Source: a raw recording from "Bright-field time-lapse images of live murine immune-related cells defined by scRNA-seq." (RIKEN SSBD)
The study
The depositors filmed single live mouse cells in bright field, then isolated each with an automated cell picker and assigned its type by single-cell RNA sequencing. One set covers three cell lines (T cell, leukemia, hematopoietic progenitor), the other primary blood cells (CD4+ T, CD8+ T and B cells).

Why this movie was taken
It is one of many single-cell recordings, collected to pair the live appearance of cells with a type defined by sequencing; it was not chosen for any event. It shows one cell typed as the T cell line, from the three-line set, apparently imaged as a mixture (inferred from the file name). Greyscale transmitted light, Nikon Ti2-E inverted microscope, 20x objective, one focal plane; there is no reporter, and brightness depends on optical contrast and focus. 30 frames, 1 min apart, 0 to 29 min. The field is 32 x 32 µm, enlarged 4x from 100 x 100 pixels (0.08 µm per pixel as shown), so fine detail is limited. The crop appears re-centred on the cell in each frame, so travel cannot be read. No treatment is recorded; medium, temperature and substrate are unknown.

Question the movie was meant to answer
What do the outline, surface and internal texture of a live cell of this type look like in bright field, and do they change over 29 min?

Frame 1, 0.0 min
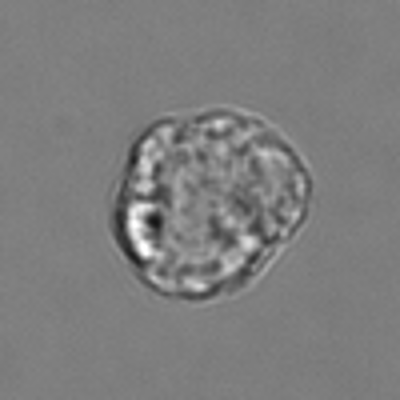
This is a single mouse cell, later typed by sequencing as the T cell line. A T cell's outline is set by an actin-myosin cortex beneath the plasma membrane: cortical tension rounds the cell, while local actin assembly or weakening of the cortex pushes out ruffles, lamellae or blebs. Inside, a large nucleus usually leaves only a limited cytoplasm for mitochondria, vesicles and the Golgi. With no reporter and no recorded treatment, the movie tests how much the unperturbed surface and interior remodel over 29 min.

The cell is now rounded but not spherical, about 15 µm across. That is much larger than a resting primary T cell (roughly 6-7 µm in mouse) and fits a growing line. Its continuous, sharp boundary suggests an intact membrane. The cortex is uneven: a broad lobe bulges from one flank, and beside it a thin, low-contrast membrane sheet spans a notch, probably a small lamella or fold. The finer-textured centre is probably the nucleus, though no envelope is resolved. Coarser, refractile material fills the periphery, most strongly opposite the lobe, where a bright crescent borders a dark spot, perhaps clustered organelles, a vacuole or a lipid droplet. One frame cannot show whether the cell is polarised for movement or merely irregular.

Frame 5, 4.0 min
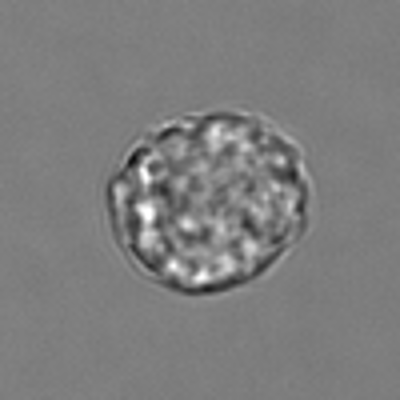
The T cell is remodelling its cortex locally within a minute or so, without settling on a front. The flank lobe and its membrane sheet subside over the first two minutes, while a small ruffle or bleb stands out from a neighbouring stretch of edge at 2 min and merges into a blunt shoulder by 3 min. The cell is nearly round at 2-3 min, about 15 µm each way, then widens again to about 16 by 15 µm at 4 min, with a thin pale margin and shallow scallops on the side opposite the original lobe. Such turnover suits brief actin-driven protrusion or local cortical weakening, followed by myosin-driven retraction, though bright field cannot separate these. Projected area dips by less than a tenth and recovers, so there is no sign of lasting swelling or shrinkage.

Inside, a compact dark body is sharpest at 1 min, faint at 2 min, and stands out with a bright surround at 3 min, nearer the upper flank. If it is one body, a single droplet or vacuole fits better than an organelle cluster. The inner pattern stays recognisable from 1 to 2 min with only slight rotation, so a large roll does not explain the loss of the lobe in that minute. The coarser texture crossing the probable nuclear region by 4 min could reflect organelle movement, cell rolling or a focus shift.

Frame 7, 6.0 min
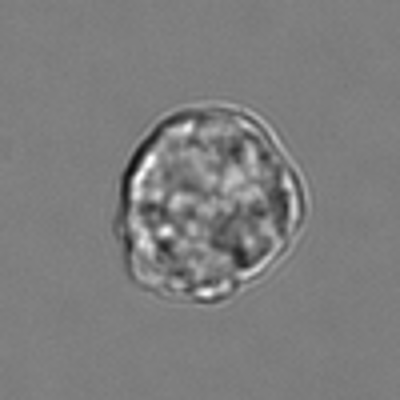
The T cell is still redistributing its cortex rather than settling into a stable round shape. At 5 min shallow lobes and notches break up much of its edge. By 6 min the upper flanks have smoothed into long arcs, while small bulges persist along the lower edge. The longer axis has turned by about 30 degrees, from mostly crosswise toward upright, with little change in projected size, which fits redistribution of cytoplasm or rolling better than swelling.

On the flank facing right, a thin, clear margin now lies outside the granular interior. It could be a broad, shallow bleb or lamella that excludes organelles, though edge refraction may exaggerate it. Myosin tension probably smooths some stretches while weaker cortex or actin assembly lets others bulge; one frame of this asymmetry does not establish a front and rear.

The internal texture changes so much each minute that organelles cannot be tracked. Several bright-dark pairs appear at 5 min, so the cell may hold several droplets or vacuoles, or the pairs may be out-of-focus granules.

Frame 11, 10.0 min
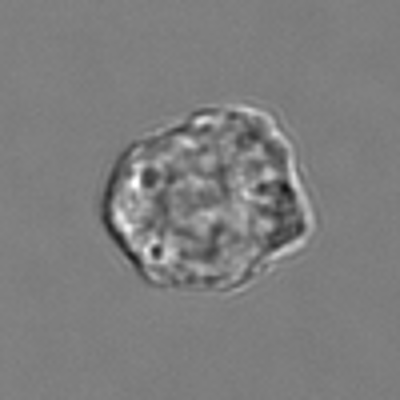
The T cell rounds up, then loses that symmetry within a single minute, so its cortex is repeatedly reshaped rather than relaxing. At 7 min it is nearly circular apart from a blunt right flank, about 15 µm across, and at 8 min only small peaks interrupt its edge. By 9 min a broad, blunt lobe extends left and the cell is already stretched crosswise to nearly 17 by 15 µm, its sharpest departure from a circle so far. At 10 min it is as long, and the right flank now forms an angular corner between shallow concavities. Projected area barely changes. Cortical tension probably dominated during rounding, before local weakening or actin assembly let these regions extend. Dark granular material reaches into the corner, so it is not an organelle-free bleb. The clear right margin seen at 6 min did not persist as a stable front.

At 7-8 min a smoother central region lies among coarser peripheral material, supporting a central nucleus surrounded by organelles, although the thick dark edge at 7 min suggests a focus change. Two compact dark bodies at 10 min could be vacuoles or droplets, but neither can be traced confidently.

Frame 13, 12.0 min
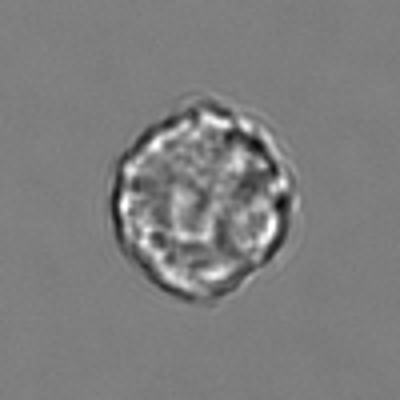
The T cell takes back the angular corner within a minute, so that extension was transient, not the start of a stable front. By 11 min the right flank is convex, while a broad dome above and a blunt corner at left remain. By 12 min these too have been reduced, leaving a small peak at the top and a shallow notch at lower right. The width has fallen from nearly 17 to about 15 µm, but the height has risen from about 15 to about 16 µm, so the cell is only partly rounded and its longer axis has swung from crosswise to upright. With projected area unchanged, this fits cytoplasm shifting as tension, probably myosin-driven, draws in the sides and a different part of the cortex yields; rolling could also contribute to the changed silhouette.

At 11 min several small dark bodies line a crescent between the left edge and a curved boundary around smoother central material. This fits organelles or droplets in cytoplasm squeezed beside a large nucleus. The boundary is not recognisable at 12 min, when the outline also thickens, so rotation or a focus change may have hidden it.

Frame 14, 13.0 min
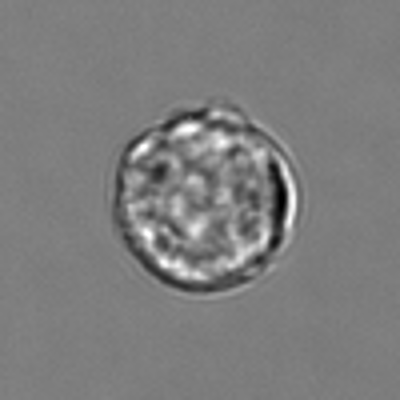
The T cell continues the rounding begun after 10 min, so cortical tension still seems to be winning over protrusion. The notch at lower right has filled in, and the long axis shortens from nearly 16 to about 15 µm, leaving the cell almost circular with no clear sign of swelling. The cortex is not uniform, though: the single peak at the top has given way to shallow scallops and a small pale cap, probably a low bleb or membrane fold where the cortex is locally weaker or actin is assembling.

On the right flank, a smooth bright rim now lies outside a thick dark crescent. This could be a thin, organelle-free bulge like the one suspected at 6 min, but refraction at a tilted edge could produce the same pair.

A small dark body near the lower-left edge keeps nearly the same place from 12 min, so it may be one vacuole or droplet, arguing against a large roll over this minute. The remaining texture still cannot be matched.

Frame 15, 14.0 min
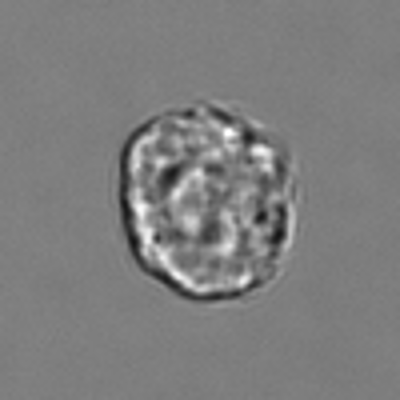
The T cell loses its near-circular shape within a minute, so this rounding, like the one at 7-8 min, is not a resting state. It narrows slightly to about 14 µm and lengthens to about 15.5 µm. The left flank flattens, with a shallow dent below it, while the upper-right flank breaks into small scallops and a faint outer fringe. Meanwhile the scallops at upper left smooth out and the pale cap flattens. Uneven cortical activity therefore seems to have shifted around the edge, probably through myosin tightening some stretches while weaker cortex or new actin lets others ruffle or bleb.

The dark crescent on the right flank fragments and its rim thins, so the suspected organelle-free bulge was either short-lived or largely refraction.

Inside, curved bright edges partly enclose a central region, perhaps part of the nuclear boundary or a fold. The dark bodies at upper and lower left lie near their 13 min positions, arguing weakly against a large roll, though their shapes have changed.

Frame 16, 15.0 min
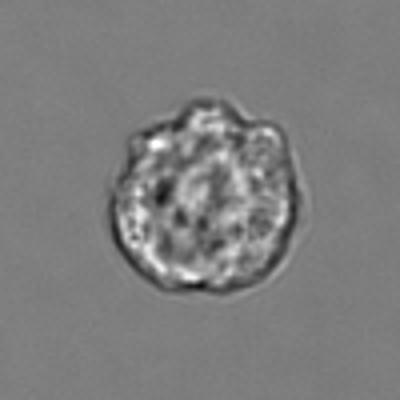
The T cell resumes protruding, this time at three neighbouring sites along its upper side, while the lower side stays a smoother arc. A rounded knob about 5 µm wide and 2 µm tall now stands at the top, where the edge was low at 14 min. It is flanked by a blunt shoulder at upper right and a small corner at upper left. Bright, textured material reaches into the knob and fine granules fill the shoulder, so neither is a clear, organelle-free bleb. Blebs in other cells typically expand for 10-30 s (PMC4632591), but cytoplasm can also follow actin-driven protrusion, and a one-minute gap cannot separate these. The indentations between them probably mark stiffer or more contracted cortex.

The flattened left flank bulges again and the width recovers to nearly 16 µm. The projected area rises by about 8%; in a single view this can come from new protrusions and slight flattening, so it does not establish a gain in volume.

The inner pattern is recognisable from 14 min, turned by less than 10 degrees and displaced about 1 µm away from the knob relative to the outline, so a large roll is unlikely to have brought the knob into view. The elongated dark body at left, probably the same one, lies 1.5-2 µm lower. Several smaller dark bodies now sit in an arc below a paler central region, possibly vesicles or droplets around the nucleus, though a focus change could have revealed them.

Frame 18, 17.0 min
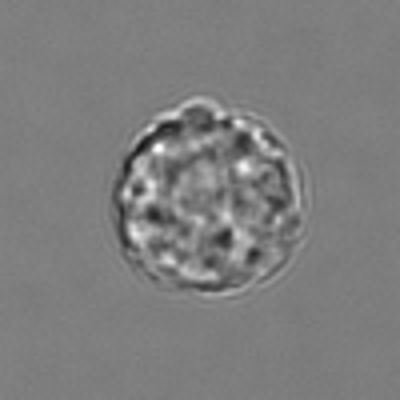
The T cell absorbs its three upper protrusions within a minute, then rounds up again while a small bud emerges. At 16 min straight flanks meet at a blunt apex, with another corner at right, as if cortical tension were pulling the edge taut between a few points. By 17 min the corners are gone and the body is nearly circular, about 15 µm across. Projected area falls back from its 15 min peak to about the usual level, so this rounding again fits tension overcoming broad protrusion rather than loss of volume.

The new bud, nearly 4 µm wide and just over 1 µm tall, has a smooth rim and even grey contents, unlike the textured knob at 15 min. It is the best bleb candidate so far: pressure probably lifts membrane where the cortex is weak or detached, although a thin ruffle seen at this focus could look similar. A fainter bump stands on the right flank. The bud lies near the earlier knob, but cortical flow and re-centring prevent assigning both to one site.

Inside, dark bodies, probably vesicles or droplets, lie left of and below a smoother central area, again consistent with organelles around a nucleus. One at left can probably be followed from 15 min, creeping down that flank by about 1 µm each minute; slow streaming or slight rotation could carry it.

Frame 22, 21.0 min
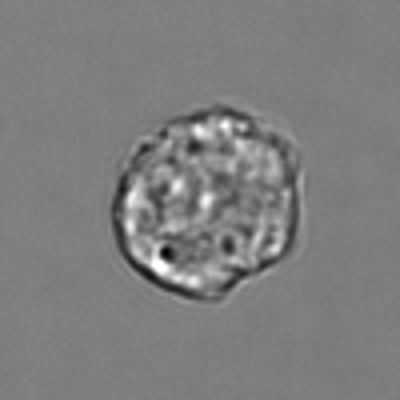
The T cell keeps shifting protrusion around its edge, now apparently in more than one form. The 17 min bud is gone by 18 min, leaving the upper edge low and the cell slightly oval, with a smooth, bright crescent along its lower right that ends in a small step. Loss of the bud within a minute fits a bleb, which other cells retract over 1-2 min (PMC4632591), though a retracting ruffle is not excluded. At 19 min the upper-left edge becomes frilled, and by 20 min it forms an angular corner with nearly parallel folds inside, more like actin-supported ruffles than a pressure-driven bleb. A broad, smooth-edged dome rises beside it at the top, perhaps where the cortex has weakened.

By 21 min the corner has been withdrawn and the dome lowered, while a sharp notch about 1 µm deep opens at lower right beside a pointed lip. Local myosin contraction could draw that notch inward, or it could be a fold between two bulges. The cell stays about 15-16 µm across.

The dark body at lower left keeps its place from 20 to 21 min, so it is probably one vacuole or droplet, and a large roll is unlikely to explain this last reshaping.

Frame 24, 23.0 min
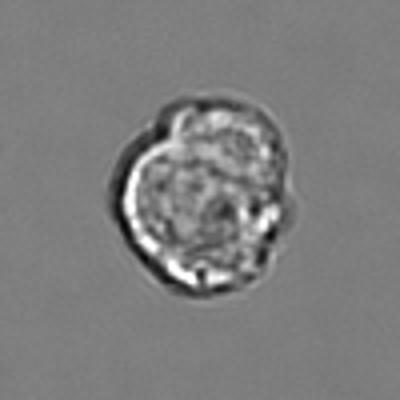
The T cell smooths its edge, then sets off a large one-sided lobe within a minute. By 22 min the sharp notch at lower right has largely filled in, but the cell is still slightly oval along a diagonal, roughly 16 by 15 µm, so tension has evened out the small irregularities without fully rounding it. A low, finely granular bulge remains along the bottom.

At 23 min a cleft at upper left separates a broad upper lobe from the smooth, curved main body. Granular material fills the lobe, so cytoplasm has entered it. Cortical contraction at the cleft may be pushing contents into a weaker region, though actin-driven extension or folding is possible. The cleft is clear on one side only, which is too little to suggest cytokinesis. A small, evenly grey bump on the right flank is a separate bleb candidate.

The thick dark-bright left margin may reflect focus or tilt rather than thicker cortex. The lower-left dark body persists at 22 min; a spot nearly 3 µm away along the lower edge at 23 min may be the same one, displaced by flow or rotation.

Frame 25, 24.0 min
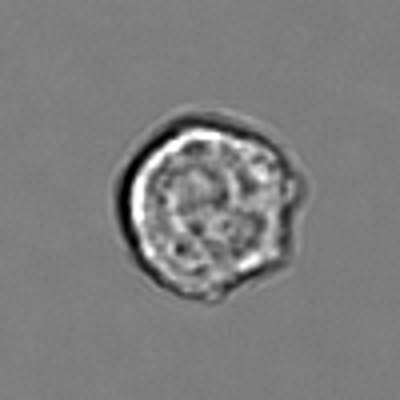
The T cell takes back the large upper lobe within a minute. Where the cleft stood, a smooth arc now runs from the left flank over the top, and the cell is about 15 µm each way, having been taller than wide. The cleft was therefore a transient cortical fold or constriction rather than a division furrow. Relaxation at the cleft, tension pulling the lobe in, or rolling could each explain its loss.

Irregularity is now confined to the right and lower edges: a shallow concavity lies between a small rounded bump and a blunt corner, with a tiny nub at the bottom. The bump sits about 2 µm above the 23 min bleb candidate, so it may be that bleb displaced or a new one, and its bright interior makes it less clearly organelle-free.

Inside, a smoother rounded area 4-5 µm across appears, partly ringed by dark and bright edges. It seems small for the whole nucleus; a nuclear lobe, nucleolus or large vacuole is possible. Two compact dark bodies below it are probably vesicles or droplets, but cannot be traced from 23 min.

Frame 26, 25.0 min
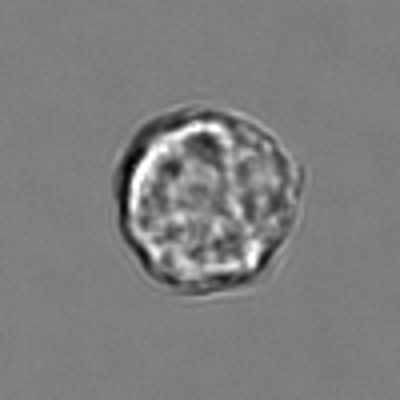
The T cell fills out its irregular right side within a minute, so weaker or newly protruding cortex again seems to have shifted around the edge. The concavity beside the small bump has become a broad convex flank, the bump is largely merged into it, and the bottom nub is gone. Including the old bump, the cell stays about 15 µm each way and its projected area does not grow, fitting local redistribution rather than swelling.

A bright curved boundary now runs from the top to the lower-right corner, setting off a granular region about 5-6 µm wide. Granular cytoplasm has probably entered a low bulge there, with the boundary marking a cortical fold. It could instead be part of the nuclear edge, or overlap exposed by a focus change. Short, taut-looking edges and a shallow notch along the lower side suggest uneven tension.

The inner pattern, including the smoother central area, stays near its 24 min position with only about 10 degrees of rotation, so a large roll is unlikely to explain the new flank. This makes a nuclear region somewhat more plausible for the smooth area, though a large vacuole remains possible. The dark bodies around it cannot be matched one by one.

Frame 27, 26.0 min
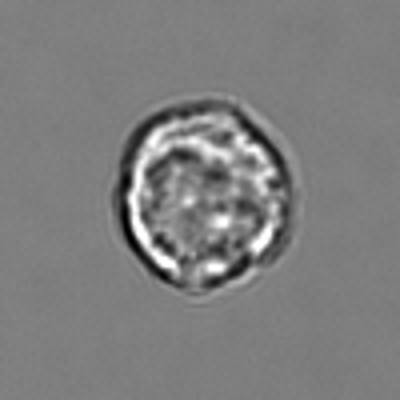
The T cell draws in the broad bulge on its right side within a minute, so the filling seen at 25 min was another short-lived redistribution. The upper-right flank is now a long, nearly straight edge. The width falls by about 0.5 µm while the height rises by about 0.5-1 µm, with little change in projected area, so contents probably shifted from the flank toward the top. Myosin tension could have flattened this stretch, although rolling could also change the silhouette. At lower right, a small, evenly grey bump about 1 µm tall sits outside the bright inner margin, a likely bleb where cortex is weak or detached, though a thin ruffle remains possible.

The boundary that ran down the right side is gone, and a similar one now arches beneath the top, separating a cap 2-3 µm deep from a large, finer-textured interior. A displaced or rotated nuclear edge becomes somewhat more plausible, but a new cortical fold or focus change fits too. The smaller smooth central area is no longer distinct, weakening the case for a stable vacuole.

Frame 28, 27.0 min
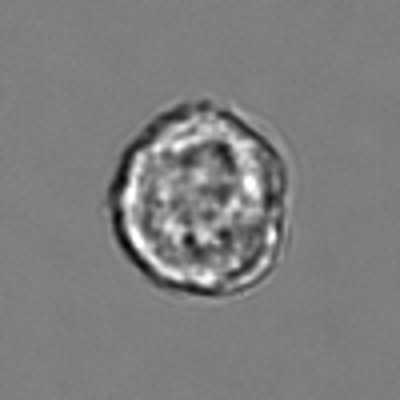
The T cell absorbs the small lower-right bump within a minute, and the notch beneath it fills in to leave a smooth arc. Its disappearance within a minute fits a bleb retracting as cortex reassembles beneath it, although a flattening ruffle could do the same. A thin margin now lies outside a dark crescent along this arc, perhaps a remnant of the bump spread along the edge or simply refraction. Higher on the right flank, a shallow, mostly grey bulge about 1 µm deep is a new bleb candidate. The upper-left flank straightens between a blunt left corner and a tiny nub at the top, suggesting uneven tension, while the cell stays about 14 by 15.5 µm.

The bright arch beneath the top persists and now bends down the right side, with a dark inner edge. This slightly favours a nuclear boundary over a brief cortical fold, but does not establish it. Two compact dark bodies in the lower interior, probably vesicles or droplets, cannot be matched to earlier ones.

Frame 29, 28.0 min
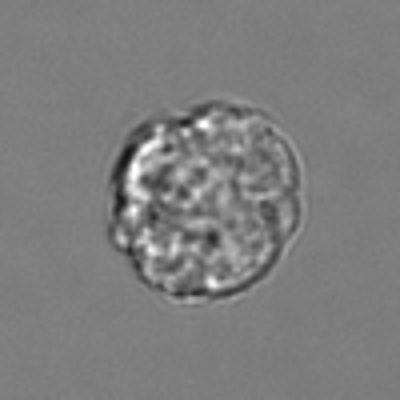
The T cell breaks its smooth, tapered outline into several bulges within a minute, so protrusion resumes at more than one site. The straight upper-right flank fills out into a broad, finely granular dome, and a notch now separates it from the upper-left flank. Width recovers from about 15 to 15.5 µm while height stays near 16 µm, and projected area rises by about 8%. Cytoplasm spreading into weaker or newly protruding cortex could enlarge this single view without any gain in volume, though flattening or rolling could contribute.

On the right flank, an evenly grey bump about 3.5 µm long and 1 µm tall lies outside a dark inner boundary, a good bleb candidate. It sits 2-3 µm below the 27 min bulge, so it may be new or displaced. A smaller lobe at lower left contains bright material and is less clearly a bleb.

The arch beneath the top is not visible, but the outline has also thinned and overall contrast has dropped by about a third, so a change of focus or height may have hidden it; its absence says little about whether it is a nuclear edge. One dark body remains in the lower interior, but could match either of the earlier pair.

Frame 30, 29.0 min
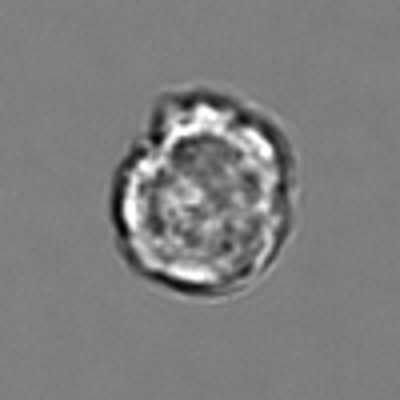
The T cell goes from scattered bulges to one lobe at the top within a minute, so the film ends with its cortex still unsettled. The lobe is about 6 µm wide and 3 µm tall, with a notch beside it at upper left. Bright, textured material fills it, so this is not a clear, organelle-free bleb; contraction at the notch may have pushed cytoplasm in, though actin-driven extension is possible. The lower-left lobe and right-hand bump largely flatten. Width falls from about 15.5 to 15 µm as height rises from about 16 to nearly 17 µm with projected area unchanged, fitting redistribution or rolling.

An arch again separates the cap from a finer-textured interior about 10 µm across. It returns together with a thick, high-contrast outline, as at 26-27 min, suggesting that the boundary persists and shows only at this focus; a nuclear boundary is more plausible, though unproven.

Over 29 min, the cell alternates between rounding and short-lived protrusion, without a lasting front or division. Its projected area ends about 8% above its typical value, a level also reached briefly at 15 min, so this is not evidence of steady swelling.

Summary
The T cell's outline probably reflects competition within its actin-myosin cortex: tension rounds the cell, while local weakening or actin assembly lets cytoplasm or membrane push out. At 0 min the cell is irregular, with a flank lobe that subsides by 2 min. It rounds at 7-8 min, stretches crosswise to nearly 17 µm at 9-10 min, turns slightly upright at 12 min and is almost circular at 13 min. Three upper protrusions at 15 min give way to a nearly circular body with one smooth bud at 17 min, gone by 18 min. Ruffle-like folds appear at 19-20 min. After its edge smooths at 22 min, a cleft lobe forms at 23 min and is withdrawn by 24 min, so it was not division. Bulges then shift around the right side until a textured lobe about 3 µm tall stands at the top at 29 min. The cell is mostly 14-16 µm across, its projected area stays within about 8% of its typical value, and its edge is continuous, with no lasting front or sign of death. Cytoplasmic redistribution explains this best. The inner pattern barely turns while a lobe subsides (1-2 min), a knob rises (14-15 min) and a flank fills (24-25 min), so large rolls do not explain those changes; elsewhere rolling could contribute.

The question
The movie answers this clearly for the outline and only partly for surface and interior. The cell is rounded but uneven, and its outline changes within one minute throughout: compare 13 and 24 min, the least elongated, with 9 and 29 min, stretched or lobed. Its surface carries lobes, scallops, notches and small, smooth bumps (17, 26 and 28 min), but bright field cannot separate blebs from ruffles. Coarse peripheral material often surrounds a smoother or finer centre, probably the nucleus (0, 25 and 29 min). Texture also changes, but focus, tilt and rolling mostly prevent assigning this to organelle movement. Two other cells of this line, filmed the same way, are of similar size and reshape at a similar rate (typically 0.3-0.4 µm of edge movement per minute), so the restlessness is not peculiar to this cell. One leukemia cell was more elongated and moved its edge about twice as much, but so few cells cannot define a type.

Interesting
1. Rounding recurs, but not at a regular interval. The cell is least elongated at 13 and 24-25 min, and also near 2-3, 8, 17 and 20 min; repetition of its elongation at 2-8 min intervals is no stronger than in the same frames shuffled, and two sister-line cells show no clear rhythm. This suggests irregular local contractions rather than a clock, with moderate confidence. Suspension-grown DT40 B cells contract strongly when microtubules are removed (PMC2705188), so microtubules may normally restrain such activity. Cortical contraction waves in mouse embryos cycle in 80-150 s (PMC8982894), which minute sampling would largely miss; filming every few seconds, with nocodazole and myosin inhibition, would test both ideas.

2. Protrusions seem to come in two forms: small, evenly grey bumps (17, 26 and 28 min) and larger, textured lobes (15, 23 and 29 min). They may be blebs and cytoplasm-filled extensions. The difference in appearance is moderately certain, the mechanisms much less so. In primary T cells, reducing Arp3 replaces lamellipodia with blebs (PMC7028084), so the balance may depend on branched actin. Imaging membrane and F-actin every second, with Arp2/3 or myosin inhibitors, could separate them.

3. Textured lobes appear along the upper side at 15, 23 and 29 min, but a preferred site is not supported. The largest extension, at 9-10 min, lies at the sides, and the farthest point of the outline falls in the upper quarter in only 8-10 of the last 18 frames, much as in another cell of the line (6-8). A persistently weak cortical site or hidden polarity remains a low-confidence idea. Three-dimensional imaging with centrosome, nuclear and ezrin markers could test whether one site is reused.

